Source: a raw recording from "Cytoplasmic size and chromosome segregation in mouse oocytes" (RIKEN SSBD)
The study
The authors artificially halve or double the cytoplasm of mouse oocytes, film them with controls through meiosis I, and ask whether cytoplasmic size affects the spindle, which has no centrosomes, and the handling of chromosomes.

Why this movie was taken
It is one of many recordings in the set, collected to compare oocytes of different cytoplasmic size. The file name suggests Figure 1C. Whether this oocyte was halved, doubled or a control was not recorded, nor was its stage at the first frame. Left: confocal fluorescence, a maximum projection of 11 planes 4 µm apart. Green (EGFP channel) is probably spindle microtubules and magenta (mCherry channel) probably chromosomes; both are inferred. Right: transmitted light, middle plane only. Field 53 µm; 200 frames about 4.87 min apart, 0 to 968.8 min; 19 are missing and black. No treatment during filming is recorded. Whole-field jumps are probably microscope re-centring, so check that the same cell stays in view. Contrast is fixed per channel for this movie, so a weak channel may show mostly background; bleaching is uncorrected. It was not chosen for what it shows and may be uneventful.

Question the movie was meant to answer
How do the spindle and chromosomes of this oocyte change over time, if at all, and how are the chromosomes arranged and distributed?

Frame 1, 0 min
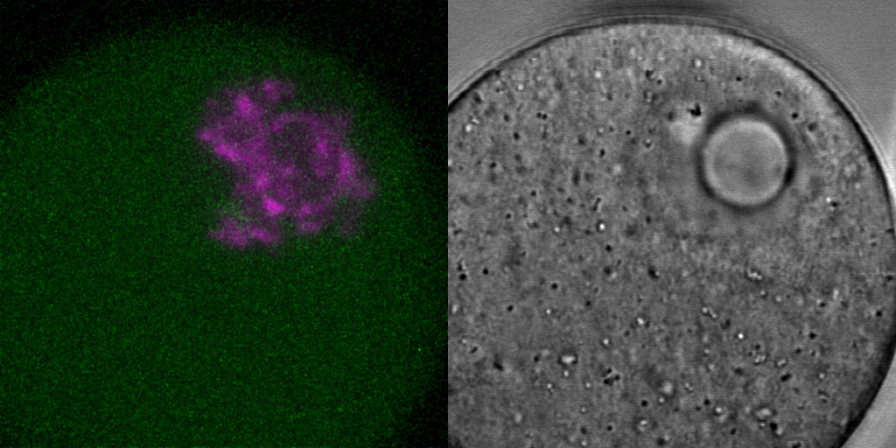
This is a mouse oocyte in meiosis I, and it appears to be at or near the end of its long prophase arrest. A single large nucleolus, about 10 µm across, is still intact off-centre near the cortex. The chromatin lies around it in clumps and strands, with a partial ring that matches its rim. No sharp nuclear envelope can be made out, only a smoother, granule-poor zone beside the nucleolus, so I cannot tell whether the envelope is intact or just starting to break down. The probable microtubule marker is diffuse through the cytoplasm, with no spindle or obvious asters.

In other mouse oocytes, resumption dissolves the nuclear envelope and nucleolus, and the chromosomes condense into 20 bivalents. Lacking centrosomes, the cell builds its spindle from microtubules nucleated around the chromosomes and at many acentriolar organizing centres, which sort into two poles over hours. The bivalents align, the spindle moves to the cortex, and homologues separate as a small polar body is extruded.

The experiment asks whether cytoplasmic volume changes this assembly and the accuracy of alignment and segregation. The visible curvature suggests a diameter near 60 µm in this plane, but with the cell cropped that cannot assign it to halved, control or doubled.

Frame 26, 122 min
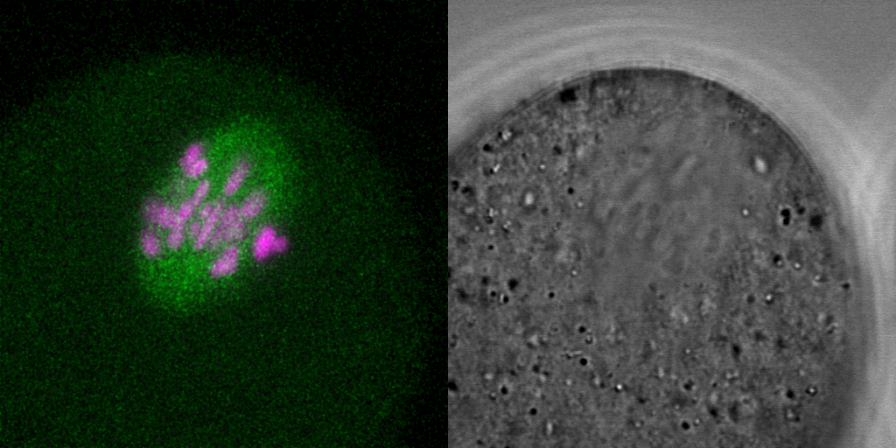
The oocyte has resumed meiosis and built a bipolar prometaphase I spindle around condensed bivalents. At 5-15 min the germinal vesicle was still intact, a granule-free sphere about 25 µm across with its nucleolus inside; by 19 min both were gone, so the nucleus broke down between 15 and 19 min. The chromatin contracted into a dense cluster by 34-39 min, when the probable microtubule marker was only just brightening beside it, as expected for assembly near chromosomes without centrosomes. By 63 min, the microtubules formed an elongated array and the bivalents had spread through it as separate rods.

Since about 80 min the bivalents have drawn toward the middle, their spread along the axis falling from roughly 20 to 15 µm. Many lie parallel to the axis, suggesting tension toward opposite poles, probably from early, still unstable kinetochore attachments. Alignment is incomplete: some sit at the spindle edge, including a bright clump. The spindle, about 25 µm long with broad poles, excludes cytoplasmic granules. Its axis has turned, though the whole cell may have rotated. Homologues have not visibly separated.

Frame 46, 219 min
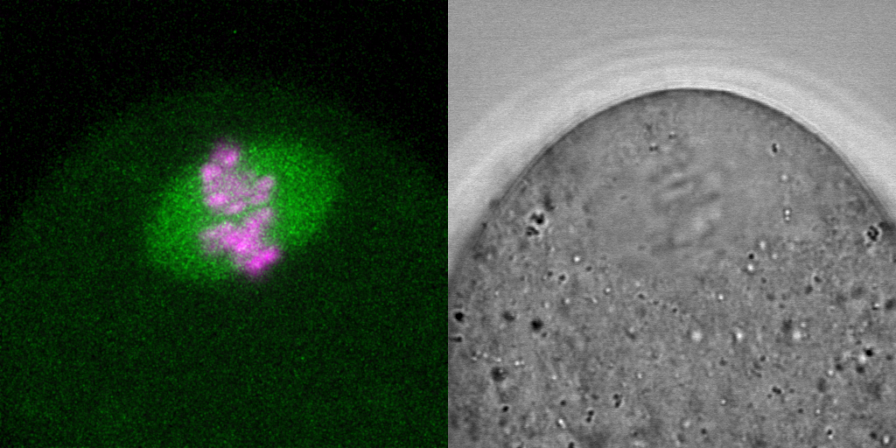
The bivalents have congressed into a compact band at the spindle equator, taking the oocyte from prometaphase to an approximate metaphase I. The approach was not steady: at 156-170 min they were still spread over roughly 17 µm of the axis, with one stray near a pole. Most then gathered between 170 and 204 min, and the band is now about 9 µm deep. This suggests attachments that kept being corrected until paired homologues were pulled evenly from both poles, probably helped by motors pushing the arms toward the equator.

The spindle stayed about 25 µm long, so the bivalents moved within it rather than the spindle shortening around them. Its outline is now a smoother ellipse and its axis has turned again. The chromosomes lie about 15 µm from the nearest cortex, some 3 µm closer than at 122 min in projection, a modest shift that leaves the spindle well short of the cortex. The cleft in the plate runs roughly pole to pole, so it parts groups of bivalents; homologues have not visibly separated. The plate remains uneven, with bright chromatin at both edges.

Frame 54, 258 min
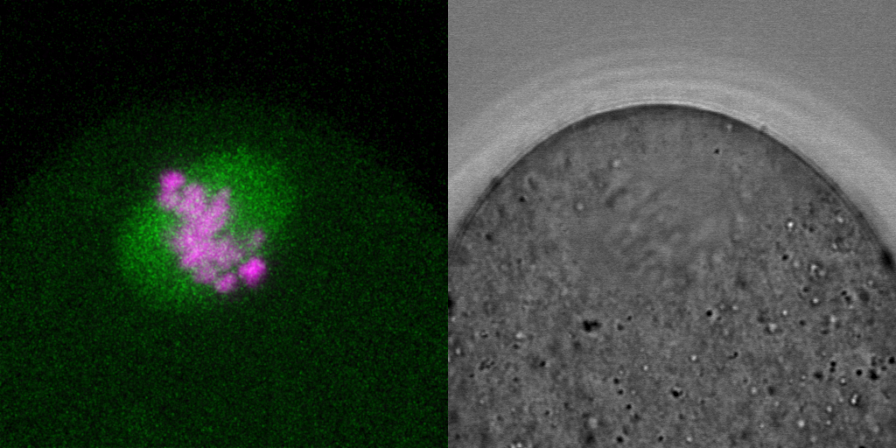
The oocyte is holding in metaphase I: homologues stay paired while microtubules keep them under tension and adjust their positions. Between 224 and 253 min many bivalents resolve as parallel rods along the spindle axis, the shape expected when homologous kinetochores are pulled toward opposite poles while chiasmata resist. The plate is not static. At 253 min two bivalents lie poleward of the others, one about 5 µm from the plate; by 258 min the band is more compact, but a faint one remains offset. This probably reflects oscillation or attachment correction, though spindle rotation could change the projected overlap.

Dense chromatin persists at both outer edges of the plate, where microtubule signal is weak, so alignment remains imperfect. The plate and spindle axis turn together, suggesting rotation of the spindle or the whole cell. The spindle remains roughly 23-25 µm long, its centre about 14 µm from the nearest cortex, with no clear migration. No two chromosome sets have parted, so anaphase has not begun.

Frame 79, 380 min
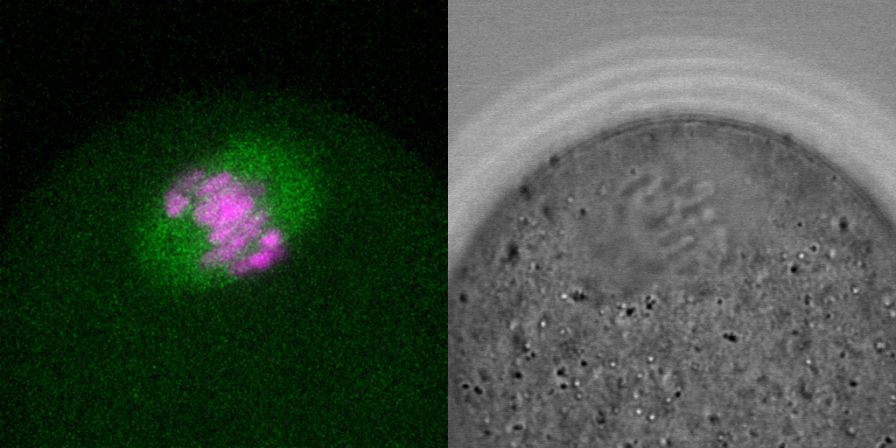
The oocyte is still in metaphase I about six hours after nuclear breakdown, with homologues paired and no two sets parting. Its plate is not yet stable. Around 297-321 min the bivalents opened into separate rods, mostly parallel to the spindle axis, over about 13-14 µm. By 360 min most had regathered into a band about 9 µm deep. Some of this is probably real movement as attachments are released and corrected, but a modest tilt of the disc-shaped plate would also widen it in projection.

One bivalent is harder to explain by tilt alone: at 341 min it lay about 7 µm poleward of the plate, and by 360 min chromatin on that side was closer. A piece is still offset there at 380 min. Such imperfect alignment may help sustain the spindle checkpoint, which delays anaphase, though nothing here reports it. The spindle stays about 23-26 µm long and swings its axis again. Its centre, about 12 µm from the cortex, has shifted only slightly, without sustained migration.

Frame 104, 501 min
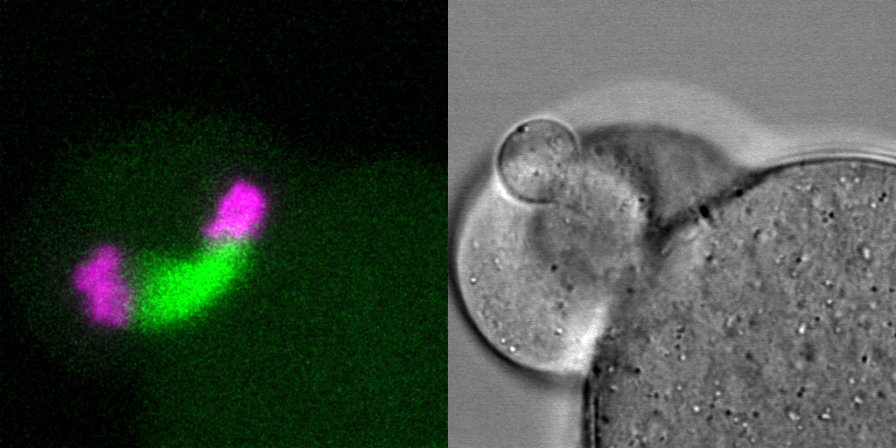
The oocyte has left metaphase I: its homologues have separated and cytokinesis is underway. The bivalents were still rearranging before this, with chromatin well off the plate at 419 min, but they kept a single broad band from 462 to 477 min. By 482 min two chromosome sets had parted about 7 µm, a few pieces still between them at the spindle edges. This fits APC/C activation and separase cutting cohesin along the arms, releasing chiasmata.

The sets are now compact and about 18 µm apart, with no visible laggards, though chromosomes cannot be counted. Between them the probable microtubule marker has brightened since 492 min into a curved central spindle, probably bundled antiparallel microtubules that push the sets apart and help position the furrow.

The spindle, off-centre throughout, neared the cortex just before anaphase: its chromosomes lay about 18 µm from it at 453 min and 12 µm at 482 min. A granule-poor protrusion rose beside the outer set by 487 min, after the sets had parted; in other mouse oocytes falling Cdk1 activity triggers actin that drives such protrusion (PMC6168559). The axis then swung some 55° as the protrusion, probably the forming polar body, grew to 22-30 µm, with a smaller bleb on it. One set lies within its outline; the other overlaps the boundary in projection, so their final partition is unsettled.

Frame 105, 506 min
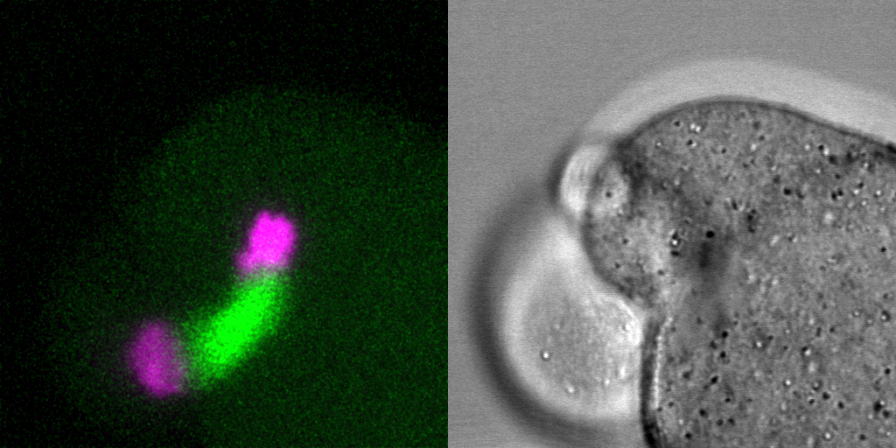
The oocyte is in late anaphase I to telophase, and the partition left unsettled at 501 min is now clearer: one homologue set lies within the protrusion, the probable polar body, and the other in the granular cell body. Their centres remain about 19 µm apart, so rapid separation appears to have finished before or around 501 min. The central spindle still links the sets but is straighter and a little narrower, probably as antiparallel microtubules bundle and the furrow begins to gather them. Its protrusion-facing end lies at the boundary between the compartments, but abscission is not visible.

The cortex is still reshaping. The cell body has a rounded lobe beside the protrusion, where a deep indentation lay before, suggesting actomyosin contraction and cytoplasmic flow. Rotation or refocusing could contribute, since brightfield samples one plane.

Both sets are compact, with no laggard visible. The polar-body set is dimmer, but depth could explain this, so it does not show unequal chromosome numbers.

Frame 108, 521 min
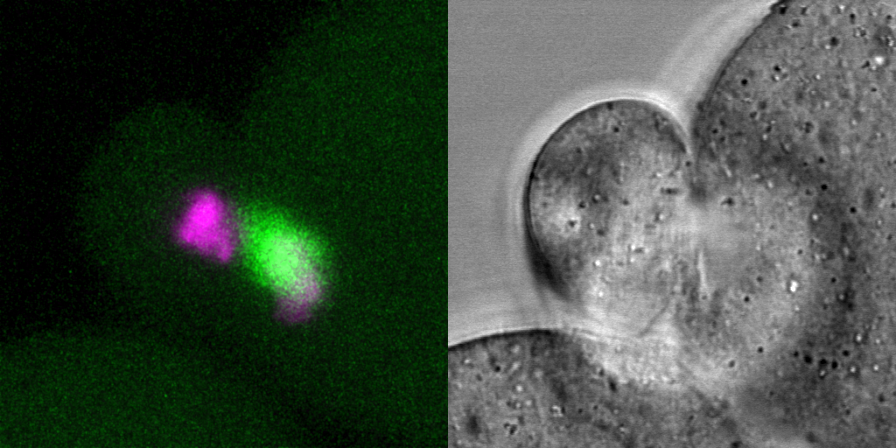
The oocyte is still in late anaphase I to telophase, with its two homologue sets joined by the central spindle, while the cortex around them contracts and bulges strongly. A granular lobe about 20 µm wide has rounded up around the brighter set. It was a shallow swelling at 511 min, notched by 516 min, and now has a sharp cleft against the larger cytoplasm. Actomyosin, recruited by chromatin or by the central spindle, probably drives this, although rotation may be exposing a cleft that already existed.

The spindle axis has swung roughly 90° in 15 min. The sets were 19-21 µm apart through 516 min and now appear about 12-14 µm apart, with the dimmer one overlapping the microtubules. Tilting into depth explains this better than the sets moving back together.

The granule-poor protrusion of 506 min has left focus, and a pale, rounded, blurred zone now lies over the granular cytoplasm where the dimmer set sits. This is probably the same protrusion carried above or below the cell body by the turn, so the dimmer set may still be inside it while the lobe belongs to the oocyte's side. The boundary between them is not in focus, and no abscission or lagging chromatin is visible.

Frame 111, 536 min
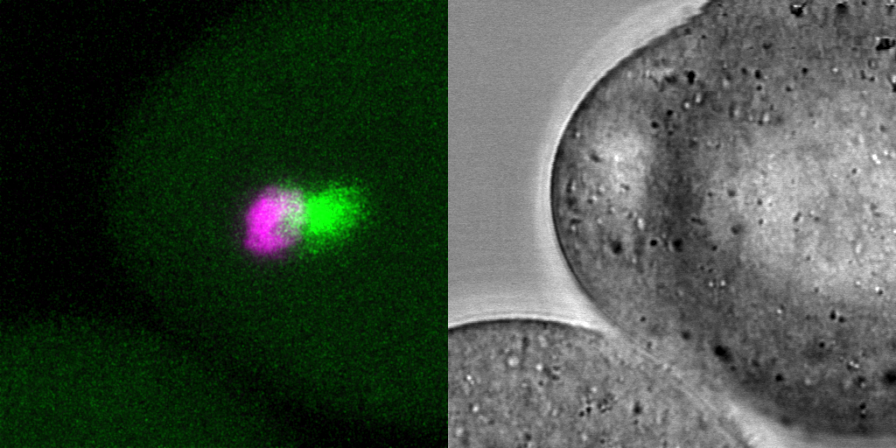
The oocyte's cortex has relaxed around the brighter homologue set, and the granular lobe that seemed to be pinching off has merged back into the larger cytoplasm. The lobe was still round and notched on both sides at 526 min; by 531 min only a shallow dip remained, and now one smooth, broad bulge is left. This suggests a transient actomyosin contraction or a regressing furrow rather than a completed polar body, though cell rotation could also have moved the cleft out of the single brightfield plane.

The brighter set stays compact against the central spindle, whose projected length falls from about 13-14 µm to about 9 µm. The dimmer set faded at 526 min and is no longer visible. Continued tilting, carrying that set deeper or outside the stack, explains both better than chromosome loss or rejoining, but some microtubule shortening is possible. The far end of the central spindle points into a pale, rounded zone about 25 µm across that lies out of focus over the cytoplasm, most likely the probable polar body seen along the spindle axis. Since the furrow itself is out of view, failed cytokinesis is unlikely but not excluded.

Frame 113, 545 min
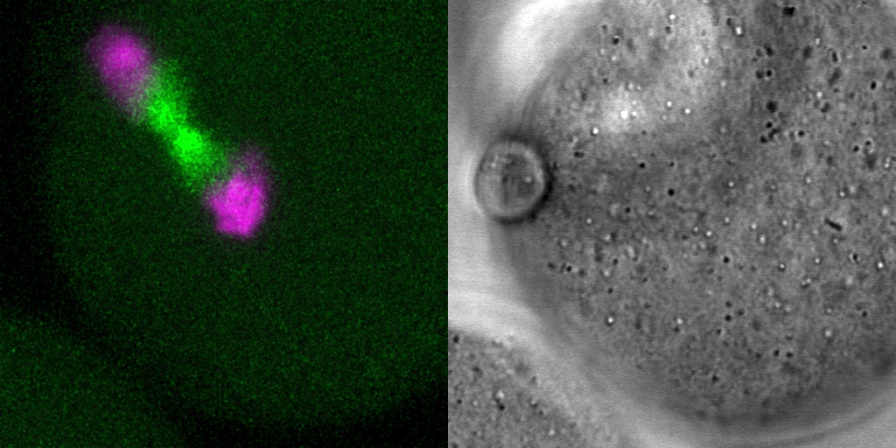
The oocyte is still in telophase I with its two homologue sets intact and apart. The dimmer set, which had faded from view, returns faintly at 540 min and clearly by 545 min, as the spindle axis swings back toward the imaging plane. The sets are about 22 µm apart, so the recent shortening was mostly tilt; real microtubule loss or rejoining is now unlikely.

The central spindle has gained a narrow waist about 4 µm wide, brightest beside it. This probably reflects antiparallel microtubules being gathered by an ingressing furrow, a step toward a midbody, which weakens the failed-cytokinesis reading. The wider profile at 536 min was partly end-on, however, and no membrane is seen crossing the waist.

The dimmer set lies near the cell margin, where the cortex is out of focus, so a polar body there is plausible but unconfirmed. A 9 µm round bleb comes into focus nearby, with no chromatin over it. The brighter set has a faint extension beside the spindle, possibly chromosomes at another depth.

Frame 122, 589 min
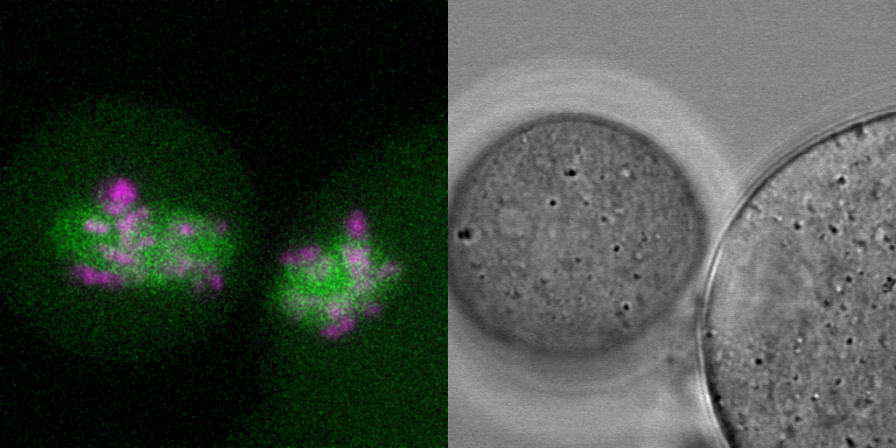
The oocyte has completed an unequal first division, and both products are now entering meiosis II, each building a spindle around its own chromosomes. The furrow gathered the central spindle to a point by 565 min, and by 574 min the microtubule bridge was gone. Two rounded cells now touch with a clear boundary, though a thin membrane bridge may persist. This rules out failed cytokinesis: the dimmer set is in the small cell, the polar body, and the brighter set in the large one.

From 574 min, the compact sets loosened into separate, still condensed chromosomes amid microtubules, with no nucleus or interphase array visible. This fits Cdk1 activity rebounding without S phase and chromatin nucleating microtubules again. The polar body, about 32 µm wide, is large enough to hold an elongated array about 22 µm long; the oocyte's is about 16 µm and less clearly bipolar, perhaps tilted. Chromosomes are scattered throughout both, as in prometaphase II, with bright outliers at the edges and no plate yet.

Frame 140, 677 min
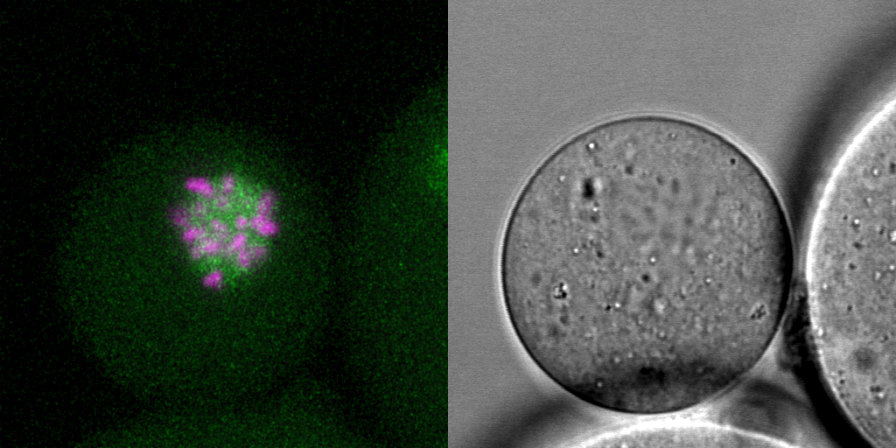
Both products of the first division have assembled bipolar meiosis II spindles and moved their chromosomes toward the equator. The chromosomes were scattered through both arrays at 618 min; in the polar body one had even strayed outside the microtubule array at 613 min, but none lay so far out at 618 min. By 647 min each cell had a band between two microtubule-rich poles, tighter in the oocyte and looser in the polar body, a metaphase II-like arrangement. Motors and end-on kinetochore attachments probably drove this. The polar body doing it in step suggests its cytoplasm shares the high Cdk1 activity and has enough tubulin.

By 677 min the polar body's chromosomes form a disc about 13 µm across over a round microtubule array, and matching dark bodies lie in a granule-poor zone of the brightfield plane. This fits a plate turned face-on better than dispersal. No sister separation is visible. The oocyte's chromosomes are now out of view.

The polar body is about 34 µm wide; the oocyte, only partly in the field, is roughly 52-59 µm, so the polar body holds perhaps a fifth of the total volume. Their combined volume fits a halved oocyte, tentatively.

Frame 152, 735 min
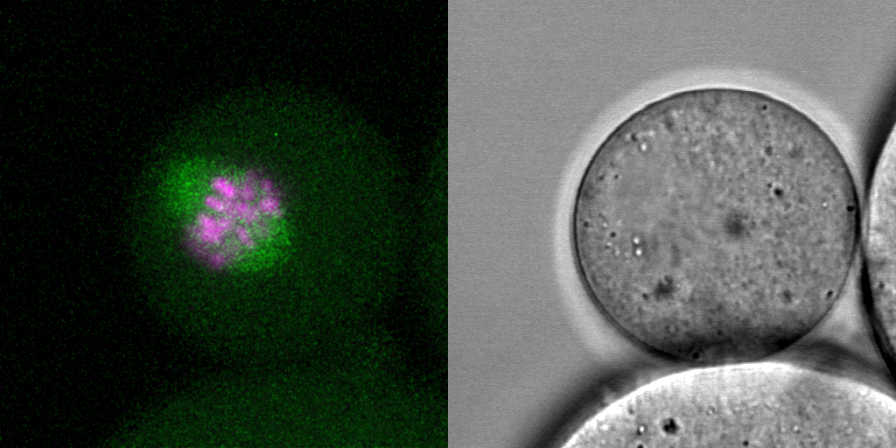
The polar body is holding a metaphase II-like state: its chromosomes stay on the equator of a bipolar spindle, and sisters do not visibly part. As the axis swings into the imaging plane by 706 min, the disc seen at 677 min becomes a band about 12 µm across and 6-8 µm deep, between two broad poles roughly 20 µm apart. It is face-on again by 725 min and oblique now, which confirms the earlier face-on reading. Shifting cytoplasmic granules suggest that the whole cell is turning.

Alignment is imperfect. At 706 and 716 min one chromosome lies about 4 µm poleward of the plate, probably through incomplete or unstable attachment; tilt now hides whether it has rejoined.

The spindle spans more than half of this 34 µm cell, so reduced cytoplasm has not prevented bipolarity. Persistence probably reflects inherited cytostatic activity, in which Emi2 restrains APC/C and keeps Cdk1 high, though neither is reported. The larger oocyte's chromosomes remain out of view.

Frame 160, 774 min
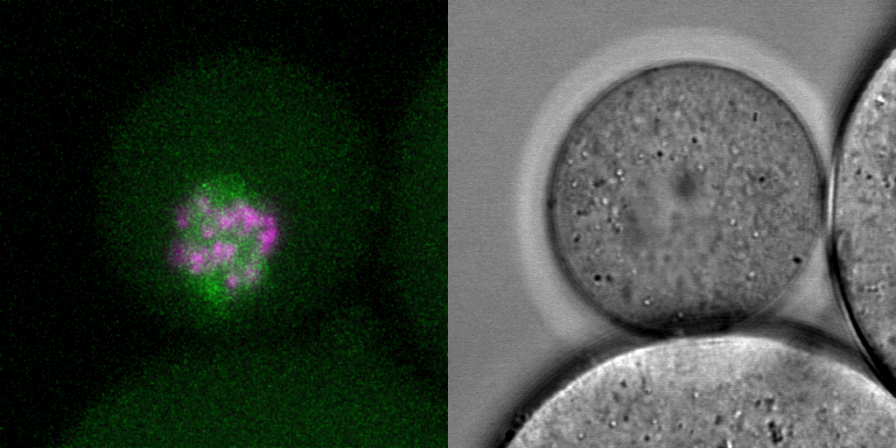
The polar body is still holding its metaphase II-like state, now for more than two hours since 647 min: the spindle stays bipolar and sisters have not parted. When the spindle lies nearly in the imaging plane at 759-769 min, its chromosomes form one bent band about 12 µm across between two broad poles roughly 19-20 µm apart. By 774 min they fill a disc of separate bodies, with microtubule signal at opposite edges. That change within 5 min, together with the shifting cytoplasmic granules, fits whole-cell rotation or spindle tilt rather than plate breakdown or anaphase.

The plate remains uneven. It appears about 8 µm deep and divided at 750 min, more compact by 759 min, but chromatin again lies about 4 µm poleward at 769 min. Tilt contributes, though incomplete attachment or oscillation probably does too; I cannot tell whether this is the chromosome noted at 706-716 min.

The spindle sits off-centre without sustained migration, and no furrow is visible. The larger cell's chromosomes remain out of view, so its meiosis II cannot be compared.

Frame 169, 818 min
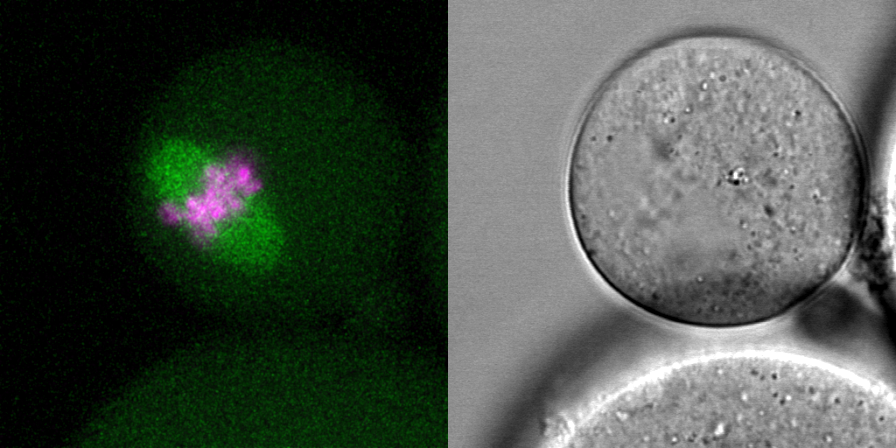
The polar body is still holding a metaphase II-like state, nearly three hours after its chromosomes first aligned at 647 min, and its sisters have not parted. From 789 to 803 min its chromosomes form a disc of separate, condensed bodies, seen nearly along the spindle axis. As the axis swings back by 818 min, they become a band about 12 µm across and 5-6 µm deep between two broad poles about 20 µm apart. The plate therefore survived this turning; actual dispersal would not be expected to recover its shape so quickly. Shifting granules again favour rotation of the whole cell.

No chromosome now lies clearly poleward, so the one offset at 769 min has probably rejoined or is hidden by overlap. One edge of the plate is still ragged. One pole lies a few micrometres from the cortex in projection, but the spindle centre shows no sustained migration.

Two large cells border the polar body, neither with chromosomes in view. The one that has touched it side by side since division is probably its sister; the other, which came up against it at about 610 min, is a neighbouring oocyte.

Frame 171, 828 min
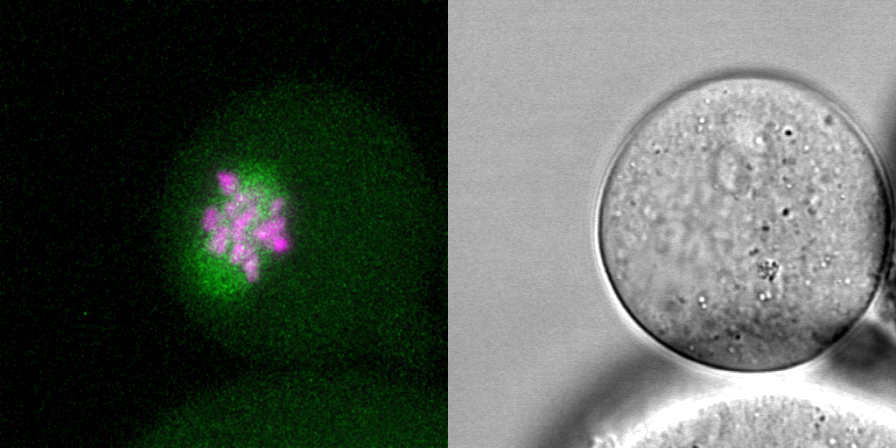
The polar body remains in its metaphase II-like state: condensed chromosomes stay grouped between two poles and sisters have not visibly parted. What changes is orientation. The compact band at 818 min has opened by 828 min into a disc-like array of separate bodies about 10 by 12 µm, overlapping microtubules that still extend to opposite sides, as expected from a plate now seen obliquely. Matching rounded bodies show in the granule-poor zone.

The projected spindle axis swings roughly 70°, mostly by 823 min. A granule cluster moves about 6 µm relative to the cell outline, also faster in the first step, supporting rotation of the whole cell rather than spindle movement alone, though cytoplasmic flow could contribute.

Single chromosomes protrude about equally toward both poles. Tilt alone could produce this, so it does not show renewed misalignment or anaphase, but one misaligned chromosome could be hidden. The spindle shows no clear migration toward the cortex, and no furrow forms.

